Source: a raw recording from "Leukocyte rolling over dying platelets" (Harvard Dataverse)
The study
Leukocytes are perfused through a flow chamber over dying or healthy platelet monolayers, at flow rates giving different shear rates, to assess binding kinetics and interaction strength.

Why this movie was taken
It is one of a collection of raw recordings, and one of two (exp16, exp19) with TRITC, FITC and occasional DIC. The platelets are probably dying (inferred, not recorded). Species, leukocyte subtype, dyes, treatment and shear are not recorded. Left panel: magenta is TRITC (labelled leukocytes, inferred; largely out of focus); green is FITC (platelet layer, inferred; possibly a surface label such as annexin V, not stated). Right panel: DIC of the same field, taken only at every 10th time point starting with the first and held unchanged in between, so its pauses and jumps are not cell behaviour. Channels were taken one after another, so moving cells are offset between panels. There are 143 consecutive frames; frame interval, duration, flow direction, flow onset and pixel size are unknown (a leukocyte is about 36 pixels across). Focus varies. Contrast is fixed for each channel. Moving cells cannot always be matched between frames.

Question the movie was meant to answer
How do perfused leukocytes interact with the platelet-covered surface, and does either the leukocytes or the platelet layer change during the recording?

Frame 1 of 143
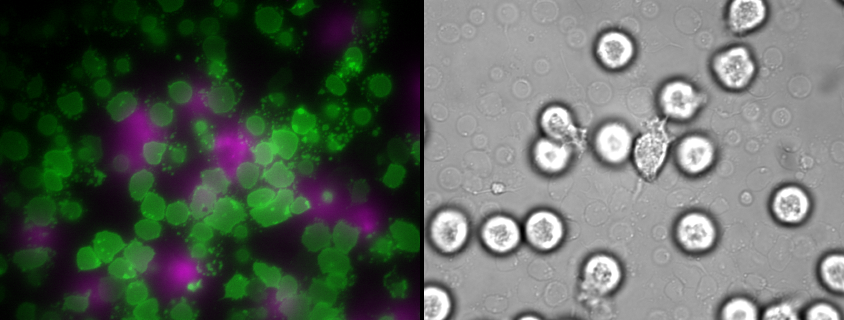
This chamber recreates a vessel wall where platelets have adhered and leukocytes in flowing blood meet them. On activated platelets, P-selectin normally catches leukocyte PSGL-1 through fast-forming, fast-breaking bonds, so cells tether and roll; integrins such as Mac-1, binding platelet GPIbα or fibrinogen, can then hold them firmly. Dying platelets also expose phosphatidylserine and shed vesicles, and they may lose or alter these ligands. The experiment asks how well such a surface captures leukocytes against shear.

The platelets have already spread into thin, rounded discs, barely visible in DIC but outlined by FITC, with gaps between them. Their FITC signal varies from cell to cell, and bright puncta fringe or surround many of them; these could be shed microvesicles, or adhesion remnants left as edges retracted. If FITC reports annexin V, the brighter platelets would be further along in dying, but the label is unconfirmed.

About twenty leukocytes lie over the layer, their TRITC signal blurred because their bodies sit above the platelet focal plane. Most are round, as expected of rolling or loosely held cells. One is elongated and granular with ragged processes, and a few others have ruffled edges, suggesting activation and firmer adhesion. A small granular body, perhaps a platelet or cell fragment, carries thin strands that look like membrane tethers. One frame cannot show who is rolling.

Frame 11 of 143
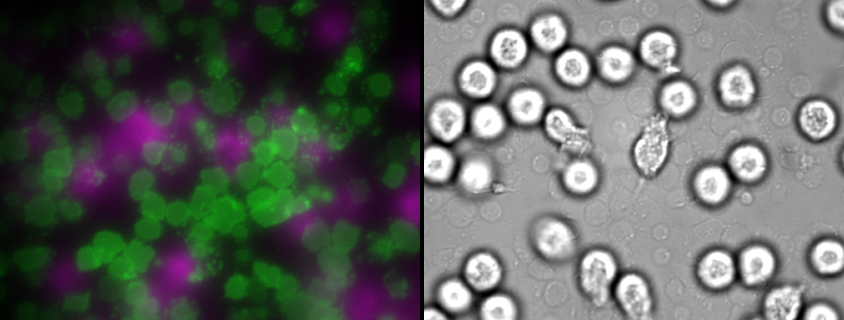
The leukocytes are now sorting into a firmly held minority and a mobile majority. Three clearly stay put: the elongated granular cell, the small cell with a ragged process, and the cell trailing ragged material lower in the field. Their TRITC signals hold position while others appear, shift and vanish around them. The held cells are the irregular ones, consistent with integrin-mediated arrest and spreading, though the receptors are not shown. The lower one now looks more elongated, so it may be deforming against its anchorage. A bright FITC-positive body beneath it has shifted and split into two spots, so this cell is probably pulling on platelet material.

Most round cells have been replaced and more now occupy the field, many in touching strings. The sharp outlines of most suggest slow travel near the surface, probably rolling, but individual paths cannot be followed. The strings could reflect leukocyte-leukocyte capture through L-selectin and PSGL-1, or simply crowding.

Elsewhere the platelets keep their positions and outlines, so passing leukocytes are not visibly stripping them away; their softening FITC edges and puncta reflect focus drift, not lost vesicles.

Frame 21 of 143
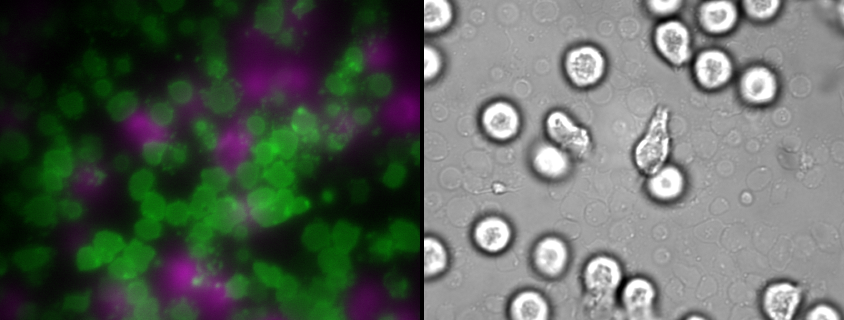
The firmly held leukocytes are remodelling in place while the round ones keep turning over. The elongated granular cell keeps its spot, but its body now bulges at the end that was tapered, leaving a narrow tail at the other; this suggests actin-driven polarisation or shifting anchorage. The two touching cells lower in the field have rounder bodies with ragged skirts beneath, perhaps thin membrane spreading over the platelets. These tails and skirts point in different directions, so shear alone is unlikely to have shaped them.

The earlier count of three held cells was too low: both of that lower pair persist, and probably a ragged cell near the field's edge.

Round cells are fewer, and most of the strings have dispersed, so those contacts were transient or reflected crowding. Round cells again touch two arrested cells, which could be secondary capture or chance.

Platelets keep their positions and FITC pattern, showing no progressive loss.

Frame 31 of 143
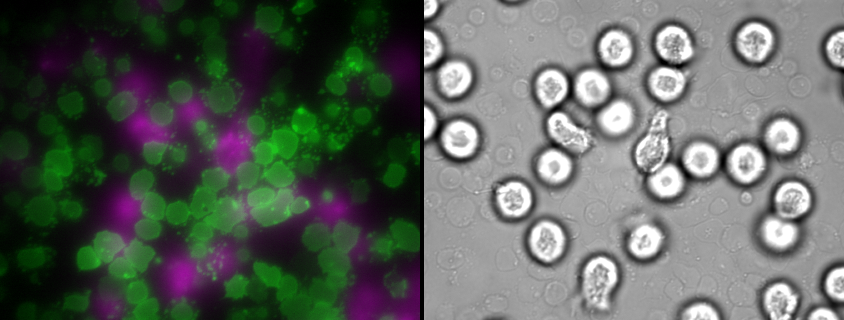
Firm arrest on this surface proves reversible for some cells. Of the touching pair lower in the field, one leukocyte keeps its place while its partner has left; a round cell now lies nearby with a faint ragged patch beside it, but whether this is the released partner cannot be told. The remaining cell has lost most of its skirt and draws out into a short tail. As it does so, the bright FITC-positive body beneath it turns diffuse and loses about half its signal, although neighbouring platelets are coming into sharper focus. The cell may be lifting, tearing or engulfing this material; removal by the departing partner is also possible.

The elongated granular cell and the small ragged cell stay anchored, with steady TRITC signals, while other TRITC signals nearby come and go within a frame or two. Those visits are too brief for arrest and fit rolling or transient tethering.

Round cells are numerous again and bunch around both anchored cells. Recurrence at these sites makes secondary capture or flow obstruction more plausible, though crowding remains possible.

Other platelet edges and puncta have sharpened again in their original places, supporting focus drift. One dim, platelet-sized FITC disc is new, beside a bright cluster near the field's edge; it either landed from the flow or was displaced from that cluster.

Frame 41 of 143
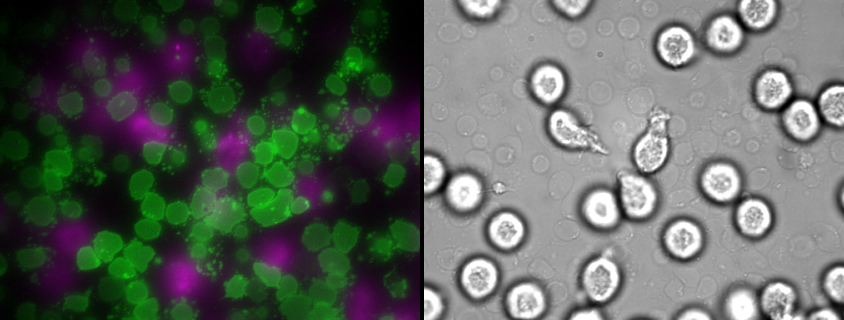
The anchored leukocytes keep reorganising their shape without leaving their sites. The small ragged cell, blunt before, has drawn out into a tapered, frayed process, while the lower cell has lost its trailing tail, rounded up and now carries a small projection on the opposite side. The elongated cell keeps its bulbous body and narrow, ragged tail. Because all three hold steady TRITC signals, they are remodelling rather than visibly crawling, probably through actin protrusion and myosin-driven retraction as adhesions turn over. Their processes still point different ways, which argues against shear alone.

Arrest does not require spreading. A nearly round leukocyte downstream of the elongated cell has kept one site in the DIC views from frame 21 to 41, with a steady TRITC signal.

The string of round cells beside the elongated cell has dispersed, so those contacts were not lasting. A newly seen angular leukocyte lies just below it, but no steady TRITC signal marks that spot before, so it may be deforming as it rolls or only beginning to arrest.

The FITC-positive body beneath the lower cell has faded almost to background, a local loss of platelet material or of its label. The rest of the layer keeps its positions and puncta, so continued traffic is not visibly stripping it.

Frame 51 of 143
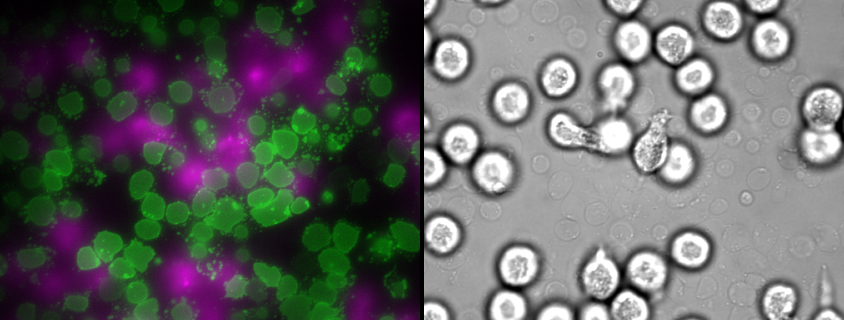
The round leukocytes are rolling slowly rather than flying past. Several TRITC signals can tentatively be matched across neighbouring frames, and they advance about a quarter of a cell diameter per frame or less, mostly in the direction the elongated cell's tail points. Such creeping fits bonds that break at the rear as new ones form in front, though near-wall drift remains possible.

The three anchored cells keep their sites. The lower cell's projection has sharpened into a point on the same side as the elongated cell's tail, and a long tapered process from a cell at the field's edge points that way too. This shared alignment with rolling weakens my earlier argument against shear, although the small ragged cell's tail still differs.

The angular leukocyte has gone, so it was not durably arrested. Round cells again touch the anchored cells, again consistent with obstruction or capture. Platelets keep their positions and FITC puncta despite this traffic.

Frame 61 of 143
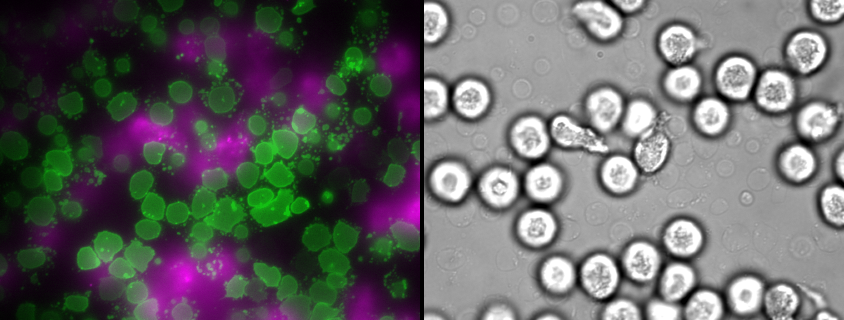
Anchorage is outlasting cell shape: the firmly held leukocytes keep their contacts while shedding or redrawing their projections. The lower cell has lost its point and rounded up, yet its TRITC signal has not moved, so retracting the projection did not release it. The small ragged cell keeps its frayed taper, and the elongated cell now looks shorter and more oval, its tail partly hidden by a round neighbour. Both carry fine, sharp TRITC puncta at the platelet focal plane; these could be labelled vesicles or membrane pressed close to the surface, as expected of close adhesion. With the point gone and the process at the field's edge now slanting, the shear alignment I suggested was not lasting.

The surface also catches material from the flow. A small FITC-positive rod appears near the field's edge at frame 53, where nothing was seen before, and stays; it is probably a platelet fragment tethering to the substrate.

Round leukocytes have gathered into new touching strings, but the round one downstream of the elongated cell still holds its site. The platelets and most of their puncta remain in place.

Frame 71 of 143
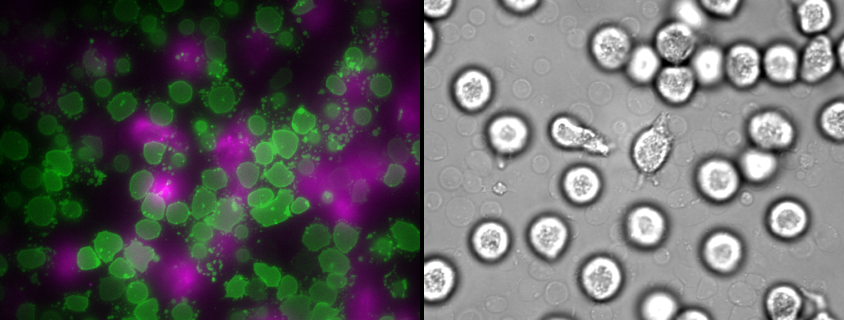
The three anchored leukocytes outlast the round cells that had crowded them. With its neighbours gone, the elongated cell shows a frayed tail at one end and fine processes at the other, suggesting attachment at both. The small ragged cell keeps its taper, the lower cell stays round, and all three TRITC signals hold still.

Most other leukocytes are still moving. One bright TRITC signal near the field's edge can tentatively be followed in the earlier rolling direction, advancing from about a quarter to two-thirds of a cell diameter per frame; such uneven progress fits a changing number of bonds. A round cell now bears a short strand on its upstream side, where membrane tethers form in rolling leukocytes. If it is one, it would lower the load on the bonds.

New round cells line up away from the anchored cells, so strings do not require them. Platelets keep their places, while a small FITC-positive body near the edge changes shape or orientation without leaving, probably a fragment flexing on its attachment.

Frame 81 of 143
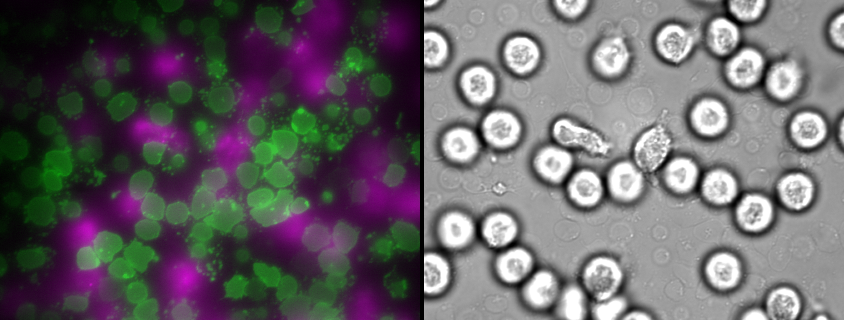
The anchored leukocytes now appear to hold up the traffic. A long string of round cells touches or nearly touches the small ragged and elongated cells, lying on their upstream side if the rolling direction inferred earlier is right. Secondary capture in other systems usually places cells downstream of an arrested cell, so this favours obstruction, though the string extends well past both cells. A second string forms near the lower cell; at its far end, a TRITC signal has held nearly still for the last few frames, perhaps a transiently bound cell with others queuing behind.

Speeds are mixed, as expected if cells differ in bond number. A round cell now sits close to where the strand-bearing one was, with a bright bead still upstream of it, so that cell may have been stopped by its tether.

The small ragged cell's rounded end has narrowed into a ruffled body, and its frayed margin now lies over one platelet. That platelet's FITC area has begun to shrink while its neighbours stay constant, the first sign that this leukocyte may be removing platelet material.

Another FITC-positive fragment appears abruptly at frame 72, upstream of the small ragged cell, and flexes without leaving, so it was probably caught from the flow.

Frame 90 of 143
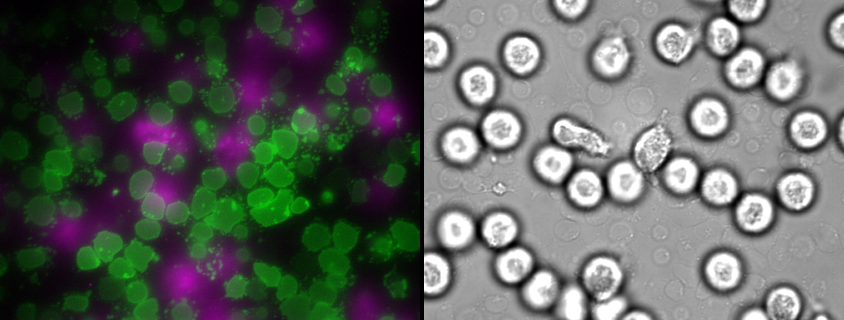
Contacts between passing leukocytes are breaking up while the firm adhesions endure. TRITC signal has largely cleared from the stretch where the long string ran beyond the elongated cell, so those cells moved on or detached, and any obstruction there was temporary. The small ragged, elongated and lower cells keep steady TRITC signals; DIC was not refreshed, so their shapes cannot be compared.

One signal below the former string can tentatively be followed over three frames in the earlier rolling direction, covering roughly half a cell diameter and then about one. Such uneven steps fit bonds breaking and re-forming. At the second string's far end, a signal lies about half a cell from the one I called nearly still, and then holds that site from frame 82 to 90. This is arrest, of the same cell or a replacement, and it outlasted the string around it.

The edge FITC fragment refolds into a branched shape and remains as a TRITC signal overlaps it, supporting flexible but secure attachment. Most platelets keep their positions and labelling. The exception is the platelet under the small ragged cell's margin, whose FITC keeps falling, which overlap or focus cannot explain because its neighbours do not dim.

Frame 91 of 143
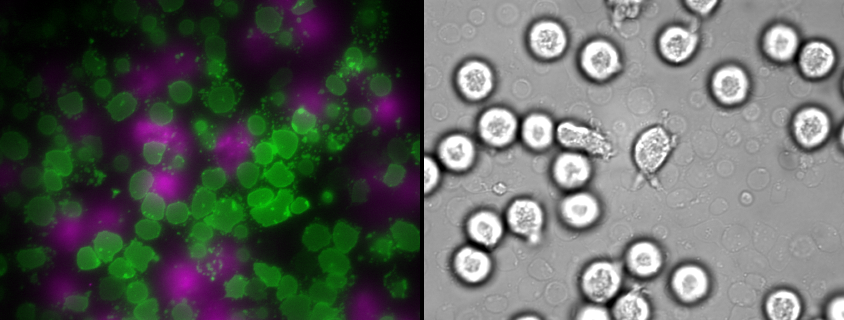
The elongated leukocyte is held by thin processes as well as its body. With the neighbouring round cells gone, it shows a splayed, forked process on the probable upstream side, while its opposite tail has thinned to a short strand. Strands on the upstream side would be well placed to bear drag, as tethers or retraction fibres do elsewhere, though the departed neighbours may simply have been hiding them.

The small ragged cell remains blunt at one end and frayed at the other. The platelet beneath the frayed side has lost its even disc of FITC and now shows a small, bright-rimmed crescent. As surrounding platelets are unchanged, this leukocyte is probably engulfing or tearing it; monocytes do take up platelets that expose phosphatidylserine (PMC4084980), but uptake is not shown here.

A round cell at the small ragged cell's blunt end looks narrowed between its neighbours, so local obstruction stays plausible even though both long strings have dispersed. The lower cell remains round, and all three anchored cells keep their TRITC signals.

One newly seen round leukocyte bears a bright knob, which could be a membrane bleb, a platelet or an attached fragment. The small granular body keeps its place and strands despite traffic nearby, and no other platelet shows clear loss.

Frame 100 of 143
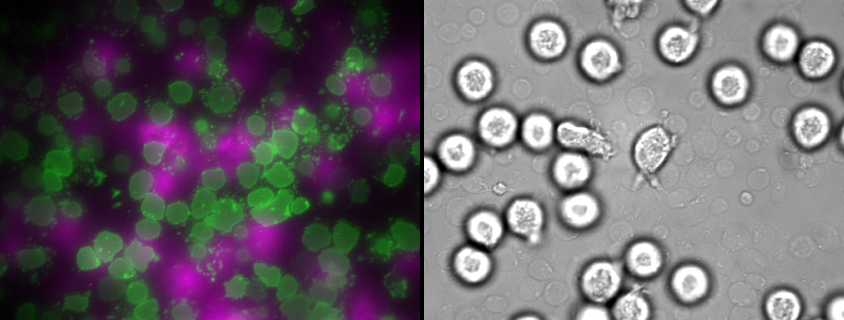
The surface is holding round leukocytes firmly as well as the irregular ones. The small ragged, elongated and lower cells keep steady TRITC signals, and so do three round cells: one downstream of the elongated cell, one near the site of the earlier strand and one beside the lower cell. DIC was not refreshed, so further remodelling cannot be judged.

In the open area beyond the main platelet cluster, one TRITC signal barely shifts over three successive frames, well under a tenth of a cell diameter. That spot then empties, a signal appears there again, and it is gone a frame later. If these are separate cells, that patch may carry more ligand or a protruding edge that slows them; chance stops or one unseen path could look similar. Another signal nearby advances about a third of a cell diameter in one frame. This mixture of pauses and steps fits the irregular breaking and forming of a few bonds.

The edge fragment has stretched from a branched shape toward a rod without leaving, as expected of a flexible body tethered at one point. The platelet under the small ragged cell's margin keeps shrinking in FITC, while a blurred FITC spot has emerged over the elongated cell's body, perhaps platelet material lifted onto or into it. Other platelets keep their outlines.

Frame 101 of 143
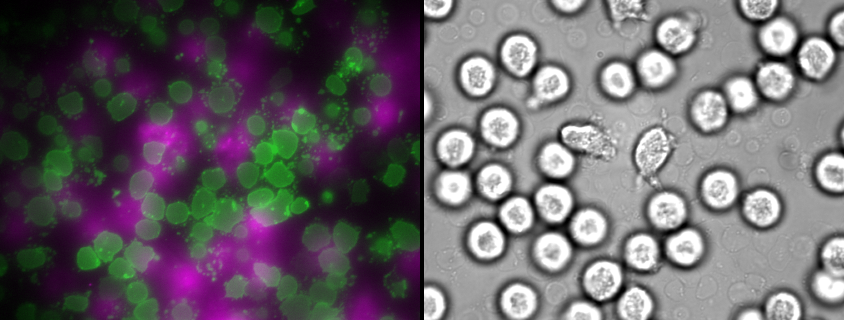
The anchored leukocytes have kept their contacts while redrawing them. Since the last DIC view, ten frames back, one limb of the elongated cell's forked process has lengthened into a bent stalk while the other has grown faint, so load has probably shifted to one attachment. The small ragged cell has broadened at its frayed side, and its TRITC signal has edged about a seventh of a cell diameter that way. This looks like spreading and slow advance over the platelet beneath, whose FITC is now a small remnant; engulfment or tearing fits better than detachment by flow, because only this platelet is lost. The lower cell stays round.

Round leukocytes are clearly more numerous, up from about 27 to 39. Much of this is denser delivery or slower transit, but some is retention, since three round cells have now kept their sites across successive DIC views. Several others press together with flattened sides on the probable upstream side of the small ragged cell, as obstruction predicts, yet another string forms far from any anchored cell, so crowding or leukocyte-leukocyte contact must contribute.

A leukocyte now covers the small granular body, whose fate is hidden. A knobbed cell appears elsewhere, possibly the earlier one after rolling. Other platelets remain in place.

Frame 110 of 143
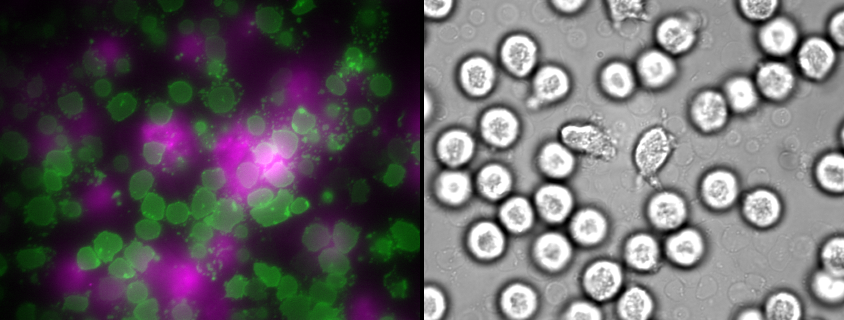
One leukocyte crosses the platelet layer in stop-and-go fashion, the clearest sign yet of intermittent binding. An unusually bright TRITC signal enters between the lower and elongated cells, jumps over a cell diameter in one frame, then slows to roughly a tenth to a third of a diameter per frame at the upstream edge of the main platelet cluster. It speeds up again over the cluster, advancing more than a diameter in the last frame and keeping broadly to the inferred rolling direction. This probably reflects a few bonds, perhaps P-selectin–PSGL-1, holding at the platelet edge and then failing. Pulsatile flow is less likely, because other signals do not surge with it. Its dimming could mean a height change, or a different cell.

It passes beside the elongated cell, which stays anchored with the small ragged and lower cells; their shapes cannot be judged because DIC was not refreshed. Platelets beneath its path keep their outlines and puncta, so these bonds yielded without visibly pulling platelets off. The small ragged cell does the opposite: its TRITC signal creeps on and the platelet beneath loses most of its remaining FITC area. Sustained spreading contact, rather than passing traffic, is what removes platelet signal here. The edge fragment curls into a hook, still attached.

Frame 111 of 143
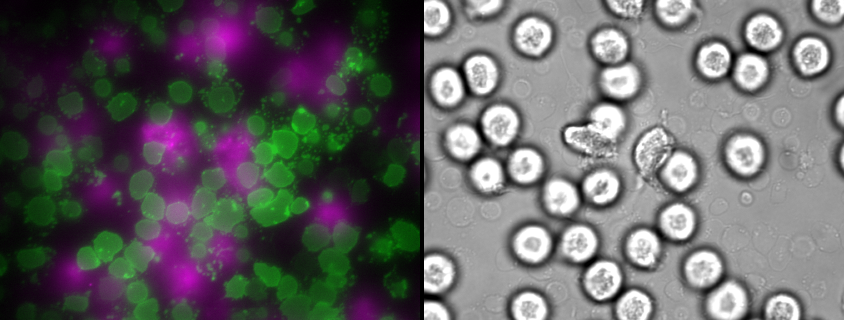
The bright stop-and-go leukocyte has let go of the main platelet cluster, and its TRITC signal is gone within one frame. Another bright signal appears about four cell diameters downstream, but cannot be matched to it. A dimmer signal nearby advances only about a quarter of a diameter, so a general flow surge is unlikely; bond failure fits better. The uncovered platelets keep their outlines and puncta, and look brighter chiefly because the overlying TRITC is gone.

A far longer hold also ends: the round leukocyte downstream of the elongated cell, in place since about frame 21, has left its site, so even long arrest without spreading is reversible.

The refreshed DIC shows the anchored cells still remodelling. The elongated cell is now wedge-shaped against a round neighbour, and the small ragged cell has a more pointed end opposite its frayed side, whose thin fringe reaches over what remains of the platelet there. That platelet's FITC is down to a few small spots. The lower cell stays round. A short string now runs from the small ragged cell on its probable downstream side, where secondary capture would place cells, so obstruction no longer explains all the strings. A small body reappears where a leukocyte had covered the granular one, which therefore probably survived that contact.

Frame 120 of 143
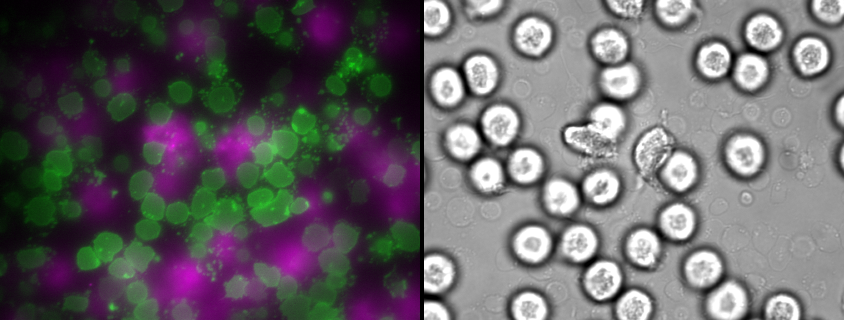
The system continues to give firm hold to some leukocytes and brief resistance to the rest. The small ragged, elongated and lower cells keep TRITC signals while neighbours pass, as do the round cells beside the lower one and near the earlier strand; DIC was not refreshed, so shapes cannot be judged.

A TRITC signal leaving the small ragged cell's side can tentatively be followed downstream. It covers about half a cell diameter per frame at first, then slows to roughly a sixth per frame and dims. Its brightness jumps partway, so two cells could be involved; if it is one, added bonds or closer wall contact may have slowed it. Near the field's edge another signal creeps about as slowly, while a signal near the lower cell advances most of a diameter in the last frame, as expected if cells differ in bond number or height above the wall.

A small FITC body upstream of the small ragged cell switches between two-lobed and elongated forms without leaving, so it is probably flexibly attached. The small ragged cell creeps on toward its frayed side, and the last FITC spots of the platelet beneath it keep fading. Other platelets keep their outlines and puncta despite the traffic.

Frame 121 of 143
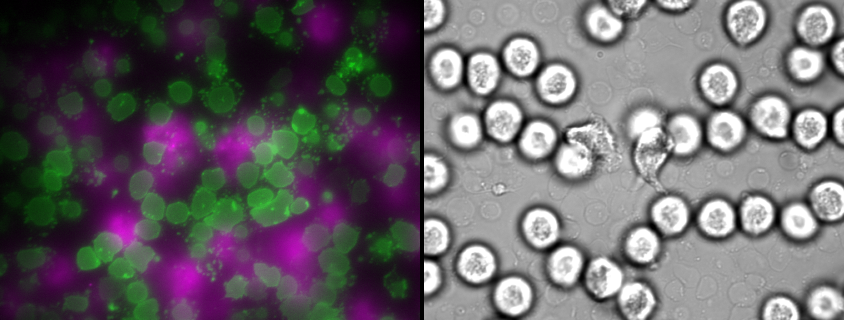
The anchored leukocytes keep remodelling without letting go. In the DIC refresh, the first for ten frames, the elongated cell has changed from a wedge into a teardrop with a long, thin tail along the line of its earlier upstream stalk, probably because its body contracted while that adhesion held. The small ragged cell has broadened into a granular fan with a frayed margin, a round cell pressed into its side; this looks like renewed spreading, though contact may also be deforming it. The fan now covers the site of the lost platelet, where almost no FITC remains. If the platelet was engulfed, its label may also have dimmed in an acidified phagosome, but shredding would look similar. The lower cell stays put but looks slightly angular.

The small granular body is exposed again in its old place, with fine strands on opposite sides. This confirms that it survived being covered, and strands on both sides help explain its secure hold.

Round leukocytes now form strings on opposite sides of the anchored pair, so neither obstruction nor secondary capture alone fits. A bright TRITC signal absent one frame earlier coincides with a round cell in DIC, so that cell probably slowed after arriving. Other platelets keep their places and FITC pattern.

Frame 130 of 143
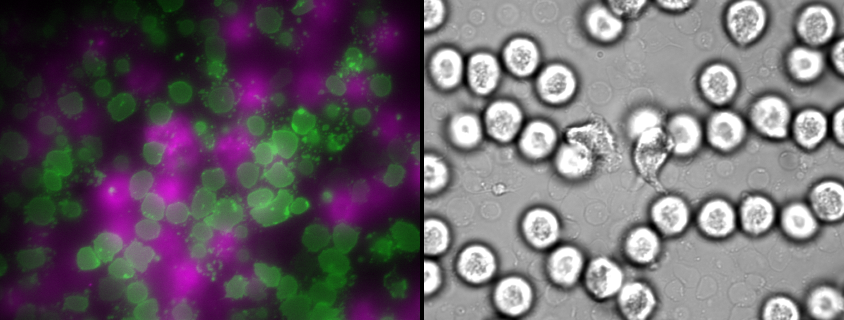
A newly arrived leukocyte is slowing towards arrest, though it has not stopped. The bright TRITC signal matched to a round DIC cell at frame 121 can be followed through this interval. It creeps about one cell diameter in nine frames, first covering roughly a sixth of a diameter per frame, then about a tenth or less. This supports the earlier idea that it slowed after arriving; gradual bond accumulation, or integrins beginning to engage, would explain the deceleration. It moves opposite to the way the elongated cell's tail pointed in the last DIC view, so that tail would be well placed to resist drag if flow follows the same line.

Other TRITC signals come and go faster, so a general fall in flow is unlikely. The elongated and lower cells keep their sites, and the small ragged cell shifts only slightly further toward its frayed side; their shapes cannot be judged because DIC was not refreshed.

Beside the main platelet cluster, a small rounded FITC body stays put as TRITC signals pass over it. The layer yields no visible material to this passing traffic, and the platelet already lost beneath the small ragged cell does not recover its FITC.

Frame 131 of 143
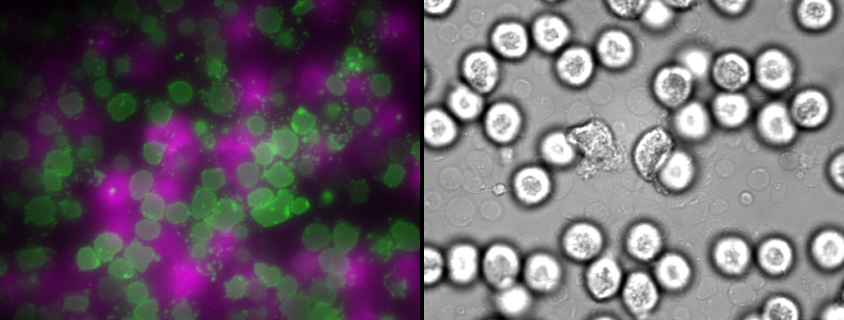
The slowing leukocyte is held but has not visibly spread. The DIC refresh finds a round cell under its TRITC signal, about one diameter from its position at the last refresh, and the signal barely moves in the latest frame. Compared with the ragged anchored cells, it probably has enough bonds to resist flow but has not yet formed spreading contacts. Spreading is not essential for a long stay: the round cells beside the lower cell and near the earlier strand have kept their sites across several DIC views.

The elongated cell's long tail is no longer clearly seen and its body is a compact oval in the same place. The tail probably retracted, though the round neighbour beside it could hide part of it. The small ragged cell keeps its broad, frayed margin with a round cell at its side, so its spreading has lasted, while the lower cell looks slightly narrower.

A small round body beyond the main platelet cluster, FITC-positive and visible in DIC, is uncovered again after a leukocyte lay beside it. It was already there in the first frame, so it is a stable part of the layer rather than a new deposit. The other platelets keep their places, except the one already lost beneath the small ragged cell.

